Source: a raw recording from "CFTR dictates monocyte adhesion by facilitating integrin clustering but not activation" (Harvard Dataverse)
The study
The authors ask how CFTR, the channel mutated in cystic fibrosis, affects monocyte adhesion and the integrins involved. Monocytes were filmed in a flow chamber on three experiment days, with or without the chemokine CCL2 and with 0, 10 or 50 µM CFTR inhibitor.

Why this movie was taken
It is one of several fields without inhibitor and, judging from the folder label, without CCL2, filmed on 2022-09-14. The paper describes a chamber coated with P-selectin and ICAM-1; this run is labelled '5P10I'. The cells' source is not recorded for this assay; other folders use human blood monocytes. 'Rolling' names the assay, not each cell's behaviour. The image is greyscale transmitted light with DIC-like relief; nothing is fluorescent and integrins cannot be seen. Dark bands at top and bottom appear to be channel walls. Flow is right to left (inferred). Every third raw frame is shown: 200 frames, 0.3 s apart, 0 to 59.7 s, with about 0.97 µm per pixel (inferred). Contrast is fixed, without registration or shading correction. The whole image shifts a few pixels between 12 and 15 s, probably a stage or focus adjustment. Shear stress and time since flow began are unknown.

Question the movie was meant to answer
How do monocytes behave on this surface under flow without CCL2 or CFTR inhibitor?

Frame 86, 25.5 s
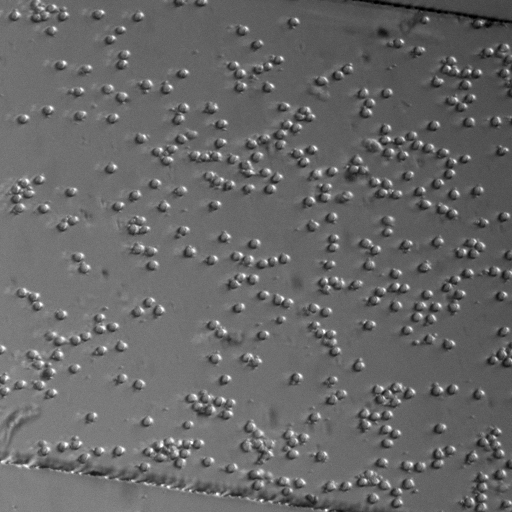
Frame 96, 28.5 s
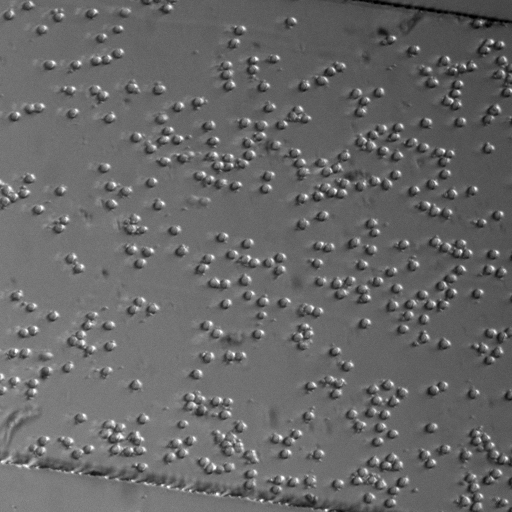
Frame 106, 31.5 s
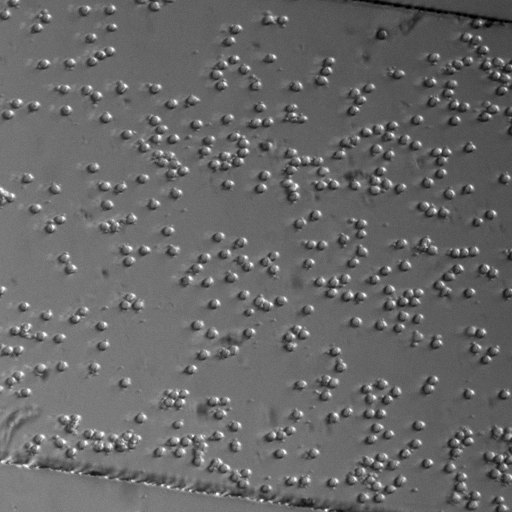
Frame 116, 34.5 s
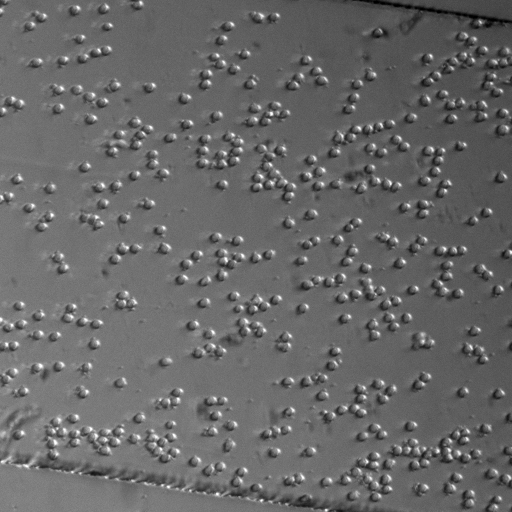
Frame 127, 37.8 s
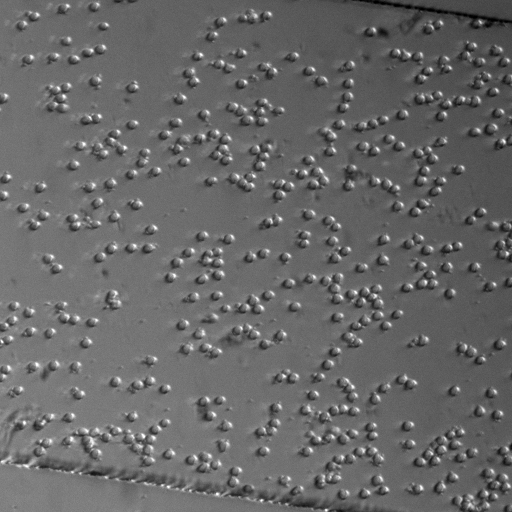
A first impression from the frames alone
Packed monocytes outrun single cells, then unfold into a single layer when they stop. Frames show groups piling up and blurring, lurching at tens to over 100 µm/s, hitting slower cells, then opening into files or one-layer patches within about a second, while single cells creep at 1-4 µm/s. Established knowledge: a cell raised off the wall feels more drag, and selectin bonds need close contact. Inference: crowding acts as a release switch (less floor contact per unit drag) and flattening as a re-capture switch, so net adhesion depends on local packing as well as receptors. The background does not predict that clumping mobilises cells.

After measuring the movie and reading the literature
Touching monocytes break loose more often under flow
In a flow chamber, settled white blood cells touching a neighbour jumped away in 1.6% of 0.3-second steps against 0.65% for isolated cells, and cells that had just landed overlapped partly spread apart within about two seconds; whether piling up causes the release is untested.

What cannot be tested comes first. These movies show no cell height, floor contact or bonds, shear is unknown, and no cell-cell bond was blocked. The first reader's release and re-capture switch is therefore a hypothesis, and its effect on net adhesion was not measured.

What is seen: on this sticky floor monocytes creep left at about 2 um/s, while some groups blur, lurch and then open out. To avoid counting cells already in motion, I kept cells settled for 1.2 s with no newcomer beside them. In the main movie isolated cells jumped in 61 of 9424 cell-steps and cells with three or more neighbours in 114 of 6751, a ratio of 2.6 (CI 1.9-3.8). Touching is the better variable: 261 of 16297, against 112 of 14459 for cells with a neighbour they do not touch. Even so, over 98% of touching cells stay put at each step.

A matched frozen-frame control gave no false jumps in the main movie. A detector-free patch test agreed in direction, 52 of 8166 touching against 14 of 4742 isolated, at less than half the rate. The steep rise with image overlap (21 of 325) has only two detector-free events and is not relied on.

Two of five other movies repeat the neighbour effect by both measures, one of them on 6 events against 1. CCL2 10 uM repeats by detector only, and two movies are inconclusive. Fast clumps occur in two of six movies; in NA 50 uM, 0 of 57 dense-object steps were fast. The clump-speed comparison is biased by the linking rules, and 'over 100 um/s' was not confirmed.

Other results go against a simple reading. With newcomers present, jumping falls with neighbour number. Creep is flat, rises or falls with crowding depending on the movie. Spreading after landing is partial (overlap 37% to 21% in 1.8 s) and partly regression to the mean, and the balls in NA field 2 mostly stay compact.

Could the data form have produced it? Projection in one focal plane can make touching cells look piled, so stacking is uncertain. Showing every third raw frame can hide collisions, so 'no newcomer' means none in the shown frames. No averaging was applied. Jumps of cells are not created by these, but their cause can be hidden.

The paper could not be opened; the record says nothing of this. The nearest paper opened, PMC3281875, shows a neighbour changing drag and favouring capture. New is only the counted association of contact with release. It is a modest, physically expected finding, useful as a warning to match clumping before comparing adhesion counts.

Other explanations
1. Collision. For: cells with newcomers jump far more (main isolated 19% vs 0.65%), though the newcomer may be the cell itself relocated. Against: the effect remains without newcomers (114/6751 vs 61/9424). Hits between the shown frames (2 of 3 raw frames unseen) cannot be excluded. 0.2 as main cause.

2. Sorting: weakly held cells gather in clumps. For: not excluded, no cell identity. Against: cells chosen as settled for 1.2 s still show it. 0.15.

3. Flow pulses. Crowded and isolated jumping are uncorrelated in main (-0.01) and NA field 2 (-0.07); outside the shift null in NA field 1 (-0.15) and NA 50 uM (+0.21). Under 0.05 for main; pulses may contribute in NA 50 uM.

4. Detection loss. Matched frozen control 0/846 in main and the detector-free rate also doubles. But the detector-free rates are under half the detector rates, so some counted jumps may be blur, occlusion or brief loss, and patch matching can itself mistake a neighbour for the cell. 0.05-0.1 as main cause.

5. Local coating or wall: the effect survives shuffling within 64-px tiles and time quarters in main. Finer patches untested.

6. True aggregates joined by cell-cell bonds: plausible for the balls in NA field 2; untested and compatible with the lead.

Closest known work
PMC3281875 (opened, passages) is the nearest paper opened: side-view flow measurement and modelling of a tumour cell meeting an adherent neutrophil. Same: a neighbour alters local shear and drag, and cells form transient aggregates. Differs: drag falls on approach and favours capture; unlike cells, no piles, no release. Left as new: only the counted association that touching monocytes on P-selectin/ICAM-1 jump more often, and their partial spreading.
PMC13685610 (opened, passages): same group's actin follow-up; nothing on clumps there.
Not opened, abstract only: PMC7808575, tumour-cell clusters break up at high shear; PMC5663538, persistence of P-selectin rolling; PMC4366508, grains under shear, an analogy.
Recalled, not found: multiparticle adhesive-dynamics work on closely spaced rolling cells, and secondary capture by adherent leukocytes. These are leads and may already cover part of this.

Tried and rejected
Speeds over 100 um/s: not confirmed. Density without contact: little effect without newcomers. Rear- or front-edge release: side of the touching neighbour gave no consistent sign (main 1.2% upstream vs 1.7% downstream; CCL2 50 uM 0.80 vs 0.38%). Flow pulses: rejected for main, not for NA 50 uM. Detector failure as sole cause: matched frozen control and detector-free check, which also removed CCL2 10 uM as a firm repeat and weakened the overlap gradient. Repeat in NA field 1 and CCL2 50 uM: inconclusive. Frames 35-59 left out of the main tests for the stage or focus shift, except the first clump/frame views. Literature: 11 calls of searching (22-24, 27-29, 35-37, 39) gave no match; the search matches words only.

